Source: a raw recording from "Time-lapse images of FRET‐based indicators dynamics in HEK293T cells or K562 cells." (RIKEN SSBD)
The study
The authors test FRET-based indicators of binding between cells by clustered protocadherins, adhesion proteins involved in neuronal self-recognition. The collection compares original with optimized linkers, and matched with mismatched protocadherin pairs.

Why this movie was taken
It is one of several recordings of the matched γB2 pair with optimized linkers. Two separately transfected populations of live human HEK293T cells were mixed and imaged 24 h later: one expresses mouse γB2 with the donor mTurquoise2 in EC1, the other γB2 with the acceptor Venus in EC5; both lack the intracellular domain. Top, cyan: donor (405 nm excitation). Bottom, yellow: acceptor excited directly at 515 nm, not a FRET channel. Both panels show the same 27.6 x 7.2 µm field in one confocal plane; 60 frames, about 1.05 s apart, 0 to 61.7 s. Between frames 10 (9.4 s) and 11 (10.5 s), a 515 nm pulse was aimed at a 2.8 µm circle, not drawn, centred about 16% from the left and 50% from the top of each panel. Donor brightening there would indicate FRET. Lightly smoothed and enlarged, fixed contrast per channel, no drift or fading correction; temperature unknown.

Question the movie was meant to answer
Do the donor and acceptor signals change after the pulse, where, and for how long?

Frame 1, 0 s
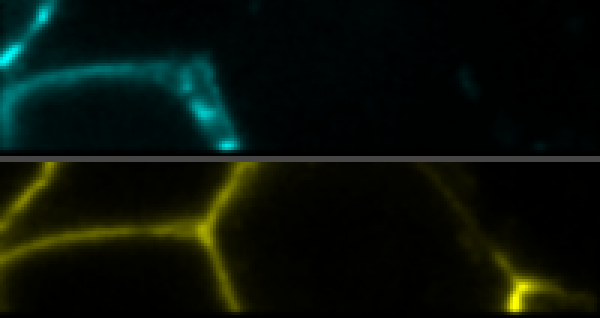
Two populations of HEK293T cells meet here, one displaying γB2 with mTurquoise2 in EC1, the other γB2 with Venus in EC5. Clustered protocadherins are known to bind their own isoform across a contact through antiparallel EC1–EC4 domains, while membrane-proximal domains pair them side by side on one cell, so bound molecules can build a zipper-like array. Antiparallel binding should bring one partner's EC1 near the other's EC5, close enough for mTurquoise2 to pass energy to Venus and be dimmed. Destroying Venus locally should release that quenching, and any later Venus return would report exchange of molecules.

Before the pulse, both proteins line the gently arched junction that will be targeted, and also the oblique contact beside it. The cell below the arch is probably the donor cell, since mTurquoise2 follows its edges, whereas the Venus-lined border leading away above the three-way junction has almost no donor and probably separates cells without it. Bright donor patches near that junction lack matching Venus peaks, so they may be folded membrane or vesicles holding unpaired γB2. The strong Venus contact far from the target has little donor and can serve as a bleaching reference. Overlap at this resolution shows apposed membranes; binding remains untested.

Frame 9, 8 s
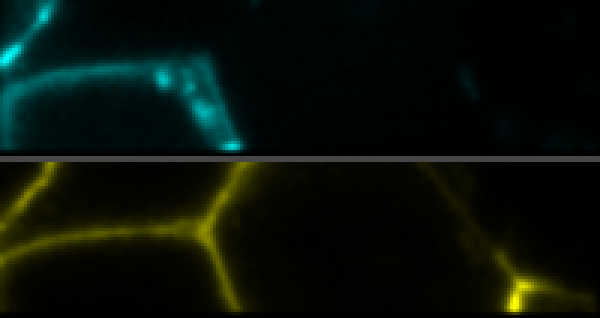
Before the pulse, the γB2 junction holds its place while the donor cell moves membrane or vesicles just beneath it. mTurquoise2 along the arched contact stays within a few percent of its starting level. Venus loses about a tenth, and the distant contacts lose some too, so this is bleaching by routine imaging, not exchange at the junction. The later test must therefore be read against a Venus signal that is already fading slowly.

The one clear change in form is a compact mTurquoise2 spot at the inner edge of the donor cell, near the three-way junction. It is faint or absent through 5 s, distinct by 7 s and still there at 8 s, while the neighbouring patches change shape. No Venus spot accompanies it, which favours the earlier idea of donor-only vesicles or folds. It probably entered this thin confocal plane from above or below, because synthesis of new γB2 would be too slow; whether it is secretory or endocytic cannot be told. The spot lies roughly 1.5 µm outside the target circle, so if it drifted in, it could mimic donor unquenching.

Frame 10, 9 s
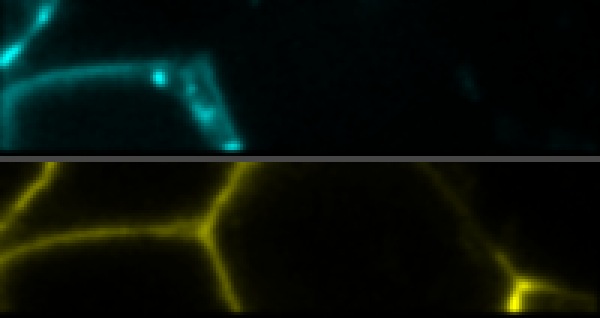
The γB2 contact is still undisturbed in this last frame before the pulse. Along the arch, mTurquoise2 and Venus keep their level and path, so this is the baseline for any donor rise or Venus loss.

Only the donor cell's cortex is moving. The compact mTurquoise2 spot under the junction becomes rounder and brighter and shifts about 0.2 µm along the arch, toward the target. The brightening probably means that a vesicle or fold moved further into the confocal plane. One step of this size could be motor-driven transport or random jostling. Because Venus shows no matching change there, the donor rise is not unquenching, and no pulse has yet been given. Even at this pace the spot would need several seconds to reach the circle, so it could not explain an immediate, arch-wide donor rise.

The patches beside the oblique contact also reshape slightly, with a dim gap separating them from the outer membrane line, which supports folds or vesicles inside the donor cell.

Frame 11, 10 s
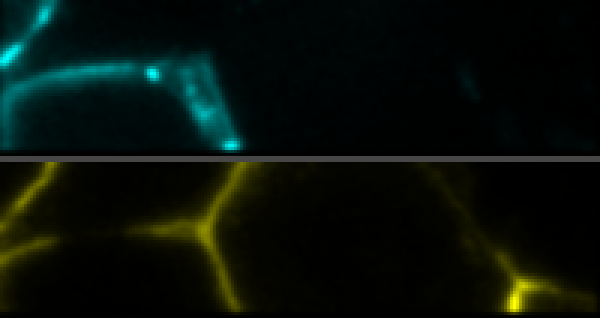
The pulse destroyed Venus fluorescence in the targeted stretch of the γB2 junction, and mTurquoise2 brightened by about 30% along that same stretch by the first frame afterwards. Venus falls to roughly a tenth over about 3 µm of the arch but persists on both sides, slightly dimmed, and at the distant reference contact, while the donor rise fades out near the edges of the Venus gap. This match is what unquenching predicts: before the pulse, Venus on one cell was taking energy from mTurquoise2 on the other. Because FRET works only over about 10 nm, γB2 molecules were probably bound across the contact, though dense crowding without binding could give some transfer. Bleached Venus can still occupy its place, so the donor rise need not mean unbinding.

The donor-cell spot moves about 0.3 µm further toward the target but remains outside it, so it cannot explain the rise. Two light effects could contribute: conversion of Venus into a donor-like product, reported for some yellow proteins but disputed, and direct brightening of the donor by the pulse, which reached 10–15% for related cyan proteins [PMC3072413]; mTurquoise2 was not among them. The mismatched pair would help test both.

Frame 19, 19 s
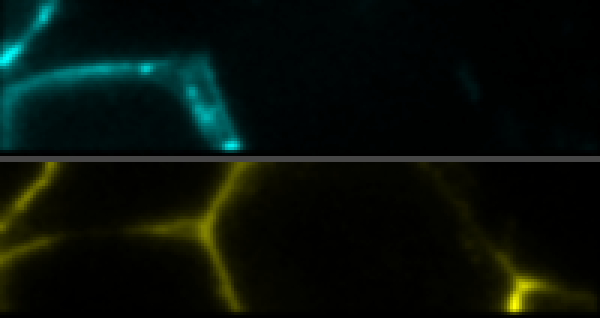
The bleached γB2 contact is exchanging very little Venus with its surroundings, and mTurquoise2 there stays unquenched. Nine seconds after the pulse, the gap holds a faint Venus trace, but nearly all of it was already present in the first frame after the pulse; no more than about 2% of the original level has been added. The donor along that stretch remains about 30% above its earlier level. Membrane proteins diffusing freely would probably have refilled much of a 3 µm gap by now, so most γB2 seems held in place. Because both partners lack the intracellular domain, this restraint need not involve that domain; a zipper of trans and cis contacts is a likely cause. In the related γB4, removing the domain allowed ordered zigzag arrays to form between cells [PMC11830823]. The small gain may also be recovery from a reversible dark state rather than movement.

The donor-cell spot reaches the junction line between 12 and 14 s, then stalls and gradually dims. It may be a vesicle docking at the membrane, but the slow fading gives no clear sign of fusion and could be loss of focus. It remains roughly 0.8 µm outside the target, so it does not explain the sustained donor rise.

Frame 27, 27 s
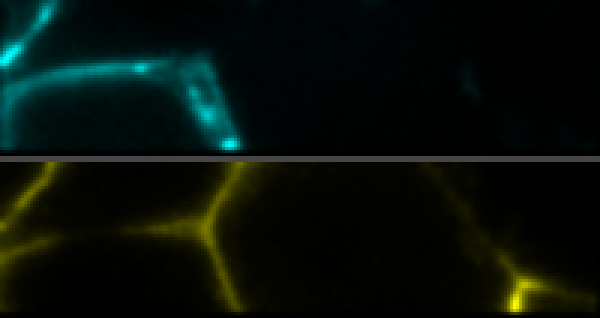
The γB2 contact is still held in place 17 s after the pulse. The Venus gap keeps nearly the same width, with only a faint trace inside, and mTurquoise2 along that stretch stays bright without a clear decline. The two signals still agree: with little intact Venus arriving, the donor has nothing to requench it. This supports a restrained, probably zipper-like array, although individual bonds could still open and re-form between neighbours without moving Venus into the gap. The sustained donor signal does not rule out a photoconverted product, which would also persist if immobile.

The donor-cell spot weakens until about 22 s. By 24 s a bright spot sits slightly inside the cell, about 0.3 µm nearer the target, and by 26 s it is back on the junction line. If this is the same body, its fading was probably movement through the focal plane and it is more likely a tethered vesicle or mobile fold than one that fused. A second spot arriving beside a dimming first one would look much the same. It still lies outside the target.

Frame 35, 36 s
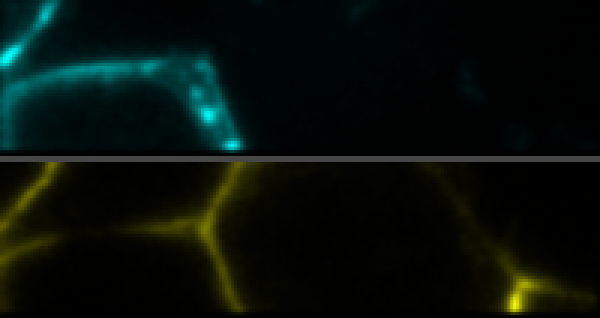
The bleached γB2 stretch remains restrained 26 s after the pulse, while donor-cell vesicle or fold traffic now reaches the target. The Venus gap keeps nearly its earlier width, with only a faint trace inside, and mTurquoise2 there stays bright, so intact acceptor is still not arriving in amounts that clearly requench it.

Between 28 and 30 s one mTurquoise2 spot becomes two about 1 µm apart. The tethered vesicle or fold may have divided, a second may have entered the focal plane, or two overlapping bodies may have separated. One stays near 0.9–1 µm outside the target. The other moves along the junction into it, advancing about 0.65 µm between 30 and 31 s, fast enough to suggest motor-driven transport. It is brightest at 32–33 s, then fades and dips into the cell by 35–36 s, probably leaving focus or being internalised.

Because Venus shows no matching loss, this brief local brightening is not new unquenching. It could inflate a donor measurement, but arrives too late to explain the initial rise.

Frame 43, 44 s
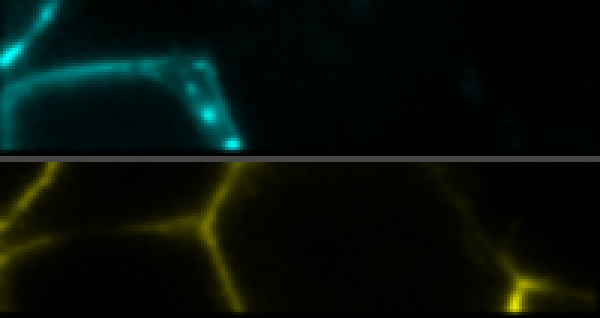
The γB2 junction remains largely locked 34 s after the pulse, while the moving donor cargo leaves it. The donor spot that had dipped below the bleached stretch is gone by 37 s, having probably left the focal plane, though breakdown or merging with membrane cannot be excluded. mTurquoise2 along that stretch now looks smoother and is still about 27% above its level before the pulse, so most of the donor rise belongs to the junction itself, not to passing vesicles or folds. The rise has eased slightly from about 31% at 20–28 s, which could mean a little requenching or donor exchange, or a small change of focus.

Venus remains depleted over nearly the same length, with only a faint trace bridging the gap. Intact γB2–Venus is therefore entering slowly at most, consistent with a trans/cis zipper whose molecules rarely exchange along the contact. The movie cannot yet tell a truly immobile pool from one that exchanges over minutes. Venus on either side is meanwhile fading under the imaging light, which would mask a small return.

The second donor spot stays put outside the target, dimmer from about 36 s, and is faint at 44 s. This again looks like slight movement in depth, since neighbouring patches largely hold their places.

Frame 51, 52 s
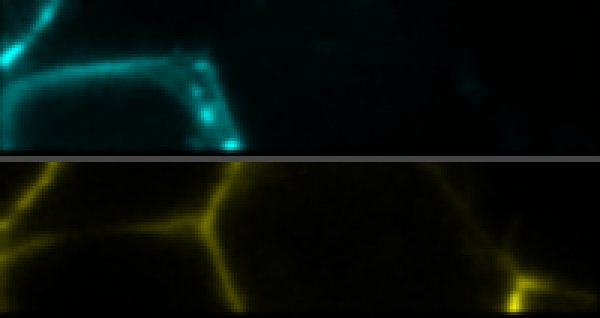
The Venus-bearing γB2 is still held in place 42 s after the pulse, and mTurquoise2 opposite it remains largely unquenched. The Venus gap keeps its length, about 3.6 µm between half-depth points, with only a faint trace inside, while the donor dims toward the three-way junction, where Venus persists. The gap's edges have barely blurred, which puts effective diffusion at a few thousandths of a µm²/s or less, very slow for a membrane protein but plausible for a zipper-like array.

This restraint is shown only for the Venus partner. Donor molecules could swap along the contact, and the donor rise has in fact eased to about 23–24%, roughly a quarter below its early value, while donor brightness at an unbleached contact nearby has held. Slow exchange of donor or Venus would do this, but slight defocus or reversal of a light effect could too.

The remaining donor spot on the junction is almost gone by 47 s and has not returned, probably by leaving focus. The donor stretch stays bright without it. A faint donor patch appears inside the oblique contact at 52 s, too briefly seen to interpret.

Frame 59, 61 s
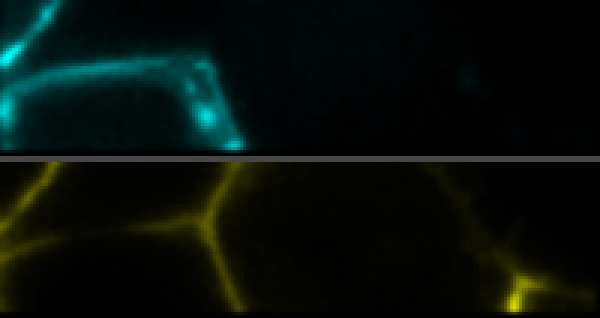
The bleached γB2 stretch ends the movie still largely locked, about 51 s after the pulse. Venus remains depleted over roughly 3 µm with only a faint trace inside, and mTurquoise2 opposite it is still about 24% brighter than before the pulse, down from about 30%. Venus beside the gap has meanwhile faded by about half under the imaging light, so the gap looks shallower without having filled, and a trickle of returning Venus could be hidden. This is expected if γB2 was bound across the contact and its Venus partner is only slowly replaced. A longer recording would be needed to measure the exchange, and the mismatched pair to test how far the donor rise depends on binding. The three-way junction has crept about 0.25–0.4 µm since the start while the distant contact stayed fixed, so the cells are moving slowly around the held stretch.

The donor cell's inner membranes remain mobile. The faint patch seen at 52 s becomes a distinct mTurquoise2 spot by 53 s, closes a gap of about 0.9 µm and joins the larger patch beside the oblique contact by 56 s, leaving one rounded body. This may be endosome-like fusion, but close packing or overlap would look the same. Another donor patch brightens at the cell's far side from about 58 s, well outside the target and without matching Venus loss, so it is probably also membrane traffic.

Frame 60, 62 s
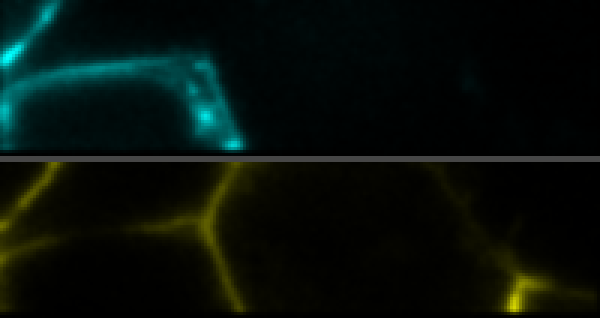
The γB2 contact does not visibly change in this last one-second step. About 51 s after the pulse, Venus is still depleted along the same stretch with only a faint trace inside, and mTurquoise2 opposite it is still clearly brighter than before the pulse. For the movie's question, the answer is a local loss of acceptor and a matching donor rise, both lasting to the end: Venus shows no measurable return, and about three-quarters of the donor rise remains. This fits γB2 bound across the contact with slow replacement of its Venus partner, although light-induced products are not excluded without the mismatched pair.

In the donor cell, the rounded body beside the oblique contact stays in one piece, which is compatible with fusion but does not prove it. The patch at the cell's far side is slightly dimmer than a second ago but still well above its level before 57 s. It has now lasted through four frames, so it is more than a flicker; membrane traffic or movement into focus would both explain it.

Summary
Two HEK293T populations meet at an arched junction, one displaying γB2 with mTurquoise2 in EC1, the other γB2 with Venus in EC5. Clustered protocadherins are known to bind the same isoform antiparallel across a contact and to pair side by side within each membrane [PMC8901172]. Such binding should place Venus close enough to quench mTurquoise2. Until 9.4 s both proteins lined the arch, with Venus fading by about a tenth under routine imaging. By 10.5 s, the first frame after the pulse, Venus had fallen to roughly a tenth over about 3 µm, and mTurquoise2 had brightened by about 30% along that same stretch. At 62 s the gap still held only a faint Venus trace, and the donor was still about 24% brighter. The Venus partner is therefore only slowly replaced, probably because trans and cis contacts hold it in an array. The donor cell's inner membranes stayed mobile: spots approached the junction from about 7 s, one entered the target around 31–36 s, and another joined a larger patch at 53–56 s.

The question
Both signals changed at the target. Venus fell and mTurquoise2 rose between the 9.4 and 10.5 s frames. Neither had recovered by 61.7 s, about 51 s later, although the donor rise eased by about a quarter, mostly after 28 s, while donor at an unbleached contact nearby held its level. The rise follows the Venus gap. Venus elsewhere shows no comparable loss at the pulse, only gradual fading: about a quarter at the distant contact and about half beside the gap by the end. That fading could hide a slight Venus return. The moving donor spots arrived too late to explain the initial rise. The movie answers clearly when and where the signals changed, but only partly how long, because the changes outlast the recording. It supports FRET between bound γB2 without proving it: photoconverted Venus or light-brightened donor [PMC3072413] remain possible. Two recordings with the original linkers lost as much Venus but gained only about 15–19% donor, against 24–52% in three with optimized linkers. This makes a light effect alone less likely, though donor-to-acceptor ratios may differ.

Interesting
1. Venus-tagged γB2 barely refills the gap, and the gap's edges hardly blur. The missing intracellular domain may help rather than hinder: γB4 without it forms ordered zigzag arrays between cells, while full-length γB4 does not [PMC11830823]. Crowding or an immobile membrane environment could contribute. I am fairly sure of the restraint, less of its cause. Bleaching full-length γB2, Venus in contact-free membrane, and cis- or trans-binding mutants over several minutes would test this.

2. mTurquoise2 spots move beneath the junction, and one advanced about 0.65 µm in a second, without matching Venus. They may be vesicles carrying unpaired γB2, but folds or focus changes are possible, and Venus can lose brightness in acidic compartments. I am moderately sure they are mobile membrane. Three-dimensional imaging with endosome markers and microtubule disruption would help.

3. Venus is strongest at a distant contact with little donor. Two acceptor cells may concentrate γB2 there through matched binding, though high expression or doubled membrane could also explain it. I am unsure. Comparing this enrichment with a binding mutant and a neutral membrane marker would decide.

